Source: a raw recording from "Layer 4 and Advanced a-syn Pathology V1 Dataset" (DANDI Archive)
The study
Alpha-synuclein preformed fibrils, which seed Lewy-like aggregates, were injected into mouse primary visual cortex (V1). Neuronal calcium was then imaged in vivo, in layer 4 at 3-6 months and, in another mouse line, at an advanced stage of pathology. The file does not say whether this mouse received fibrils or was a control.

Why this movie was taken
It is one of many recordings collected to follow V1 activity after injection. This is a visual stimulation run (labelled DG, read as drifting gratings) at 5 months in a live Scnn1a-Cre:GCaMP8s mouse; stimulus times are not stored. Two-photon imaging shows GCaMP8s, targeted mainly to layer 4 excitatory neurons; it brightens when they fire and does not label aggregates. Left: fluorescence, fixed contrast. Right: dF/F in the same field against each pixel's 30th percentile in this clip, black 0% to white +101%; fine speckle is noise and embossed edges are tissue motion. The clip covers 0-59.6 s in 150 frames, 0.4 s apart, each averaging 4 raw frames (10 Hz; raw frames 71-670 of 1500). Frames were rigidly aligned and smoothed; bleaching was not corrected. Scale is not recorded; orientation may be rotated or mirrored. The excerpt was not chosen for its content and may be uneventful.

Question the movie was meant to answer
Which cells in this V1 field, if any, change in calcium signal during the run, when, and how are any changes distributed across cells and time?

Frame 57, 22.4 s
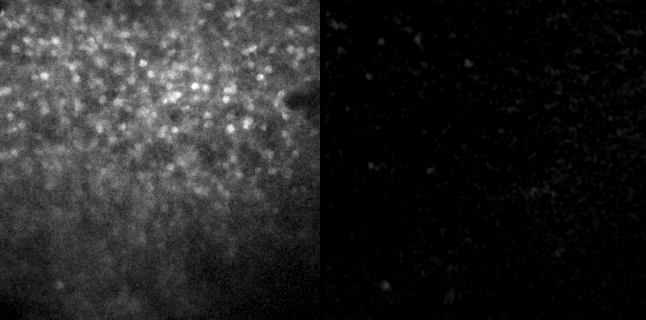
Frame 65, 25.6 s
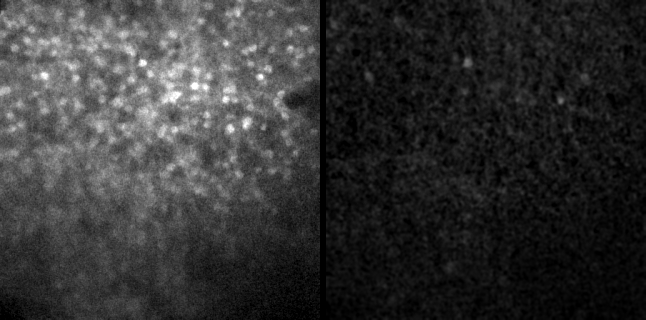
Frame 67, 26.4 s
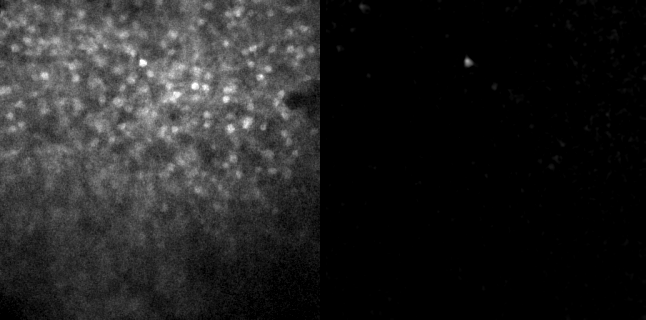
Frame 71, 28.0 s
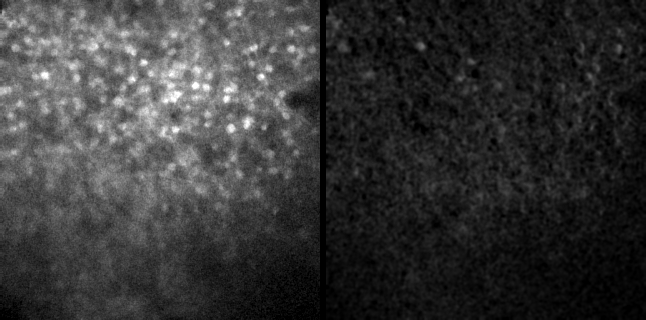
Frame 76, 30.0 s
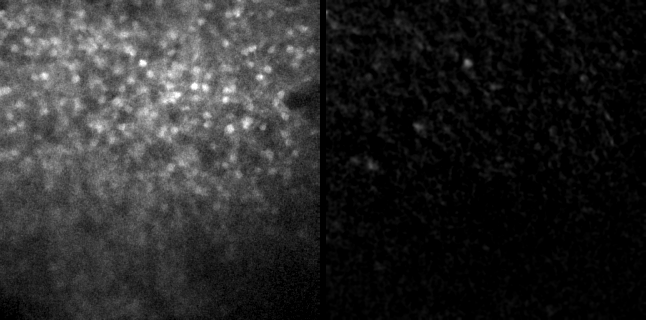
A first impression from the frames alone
The 4 s locked neuron fits a 32 s stimulus block: four cycles on, four off, then on again. Onsets noted at 21.6, 25.6, 29.6 and 33.6 s are followed by cycles without a locked response (37.6-49.6 s), then onsets at 53.6 and 57.6 s. The last two come exactly 32 s after the first two, that is eight 4 s cycles. Inference: an ordered sequence of eight stimuli would explain both the 4 s spacing and the skipped cycles that the notes left unexplained. Four neighbouring steps on would mean broad direction tuning. The idea predicts further onsets near 61.6 and 65.6 s, just after the clip. Only two onsets test the repeat, one smaller rise near 36 s departs from it, and the stimulus order is unknown.

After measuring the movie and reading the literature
A 4 s cell; its 32 s repeat is unproven
One visual-cortex cell brightens mostly on a 4-second rhythm also seen in four of six recordings and probably set by the stimulus, but the claimed 32-second repeat is not shown: it rests on two matches in this cell, the repeat predicted at 1.6 s is missing, and the other cells give only suggestive support.

The decisive tests of this idea, onsets at 61.6 and 65.6 s, the whole 150 s run and the stimulus log, cannot be made here. Tests possible within the clip mostly do not support a 32 s repeat in this cell.

The cell itself is real: a compact soma brightening in place, unrelated to residual motion. Of ten jumps, seven lie on a 4 s grid and three do not. Counting events equally, the locking is not significant (p 0.11); weighting by amplitude with 4 s fixed beforehand it is (p 0.003), but not if any period is allowed (p 0.13). The period is credible because other cells share it: 17 of 284 in this movie pass a 1% test at 0.25 Hz against 2-4 at control frequencies. It appears by this count in 4 of 6 movies and is near chance in two. A visual schedule changing every 4 s is the likely cause, inferred and not logged.

For the 32 s block, the clip offers seven cycle pairs. Two are both on, which the note used; two mismatch. The repeat expected at 1.6 s is absent, and the omitted response at 9.6 s has only a weak partner. The amplitude correlation at 32 s is not significant and 28 s scores higher; the trace correlation fails correction for lag choice (0.72).

The population gives suggestive support. My first pooled test gave p 0.001, but simulations of untuned noise showed that test was biased. Against surrogates that keep correlations between cells, 32 s gives p 0.015 as the prespecified lag and 0.195 across lags; a weaker null that breaks those correlations gives 0.005 familywise. A fold test gives 0.064, and onset-template tests are inconsistent.

An ordered sweep with broad tuning fares worse: 0 of 25 mildly direction-selective and 1 of 25 strongly selective simulated sweeps combined the observed 16 and 32 s values. If the order is not sequential, consecutive responses say nothing about tuning width.

Processing: averaging four frames gives 0.4 s steps, blurring onsets; 4 s is exactly ten steps, but averaging creates no such rhythm, and phases differ between cells. Saturation trims the peaks. The 60 s excerpt is the main limit: it allows under two cycles of 32 s, so chance pairs look like repeats. Whole-field signal also carries 4 s power (ratio 6.4 in main, 43 in one movie), so some neuropil or light contribution is possible.

The nearest work opened, PMC6971207, images layer 4 responses to eight gratings in random blocks. Nothing biological remains new, and treatment is unknown.

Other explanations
1. Eight or more stimuli in block-random or other non-repeating order, the cell's match being chance. For: 2 of 7 pairs mismatch, familywise p 0.72; block randomisation is used in PMC6971207, PMC5039332 and PMC6448874. Against: 0 of 25 simulated block-random sets reached the real 32 s z, though simulations lack real slow correlations. Likely 0.35.
2. Ordered 45-degree sweep (the note). For: 15 of 25 simulations with mild direction selectivity reach the real 32 s value. Against: 0 of those 25 also show a 16 s value as low as observed (1 of 25 with strong direction selectivity). Likely 0.07.
3. Fixed scrambled order of eight, repeating: 4 of 25 and 3 of 25 simulations match on both 16 and 32 s; but the simulated means give no raised 12 and 20 s lags as in the data. Likely 0.35.
4. A shared pseudo-random list with no period: 0 of 25 reach 32 s; no consistent cross-movie alignment (poor phase). Likely 0.13.
5. Arousal, intrinsic bursting or slow correlated drive. For: 3 of 10 jumps off-grid; max-over-period p 0.13; the cell's peak phase is 1.62 s against 0.23 s for the strongest 57 cells, which may mean a different part of the cycle. Likely 0.1 as main cause.
6. Periodic optical contamination, such as monitor light. For: whole-field 0.25 Hz ratio 43 and 12.9 in two movies (6.4 in main), and off-cell patches pass in 11/150 there, 4/150 in main. Against: main-movie cells 17/284 against 2-4 at control frequencies, traces are surround-subtracted, and the target's soma brightens alone. Neuropil response explains the same. Likely under 0.05 for this cell.

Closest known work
PMC6971207 (passages opened) is nearest: Scnn1a-Cre layer 4 imaging in V1, eight drifting directions, 3 s with 5 s gray, pseudo-random in blocks. Same cell class and assay; differs in 8 s cycle, random order, one-photon endoscopy.
PMC7092962 (passages opened): nearly all layer 4 cells respond to drifting gratings; 6.5 s gratings, 13 s blank.
PMC6448874 (passages opened): eight directions, 3 s plus 5 s gray, random order per repetition.
PMC5039332 (passages opened): 670 ms gratings, 3-5 s gray, block randomised.
PMC8643497 (passages opened): fibril-seeded mice, hyperactive somatosensory layer 2/3; no gratings in the passages read.
PMC11291145 (abstract only).
Left as new: nothing biological; at most an inferred 4 s cadence for this undocumented dataset.

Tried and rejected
Population onset counts: no 4 or 32 s peak. A check crashed after one movie; its main-movie cycle test gave p 0.20 at 32 s. Onset-template cycles: phase poorly found, p 0.28, still inconsistent over all start phases. Cross-movie alignment of cycle matrices: scattered hits only. Matching the target in other runs: fields differ, r 0.10 and 0.22. Period fold: 32 s best of ten but p 0.064. Block-permutation p values of a check: withdrawn as inflated after checks. My first reading of the 8, 12, 20 and 44 s lags as an eight-step pattern is also withdrawn: 8 s is below the null, 20 and 44 s are familywise 0.07 and 0.445 under the shared-phase null. Framewise 4 s permutation: replaced by event tests.

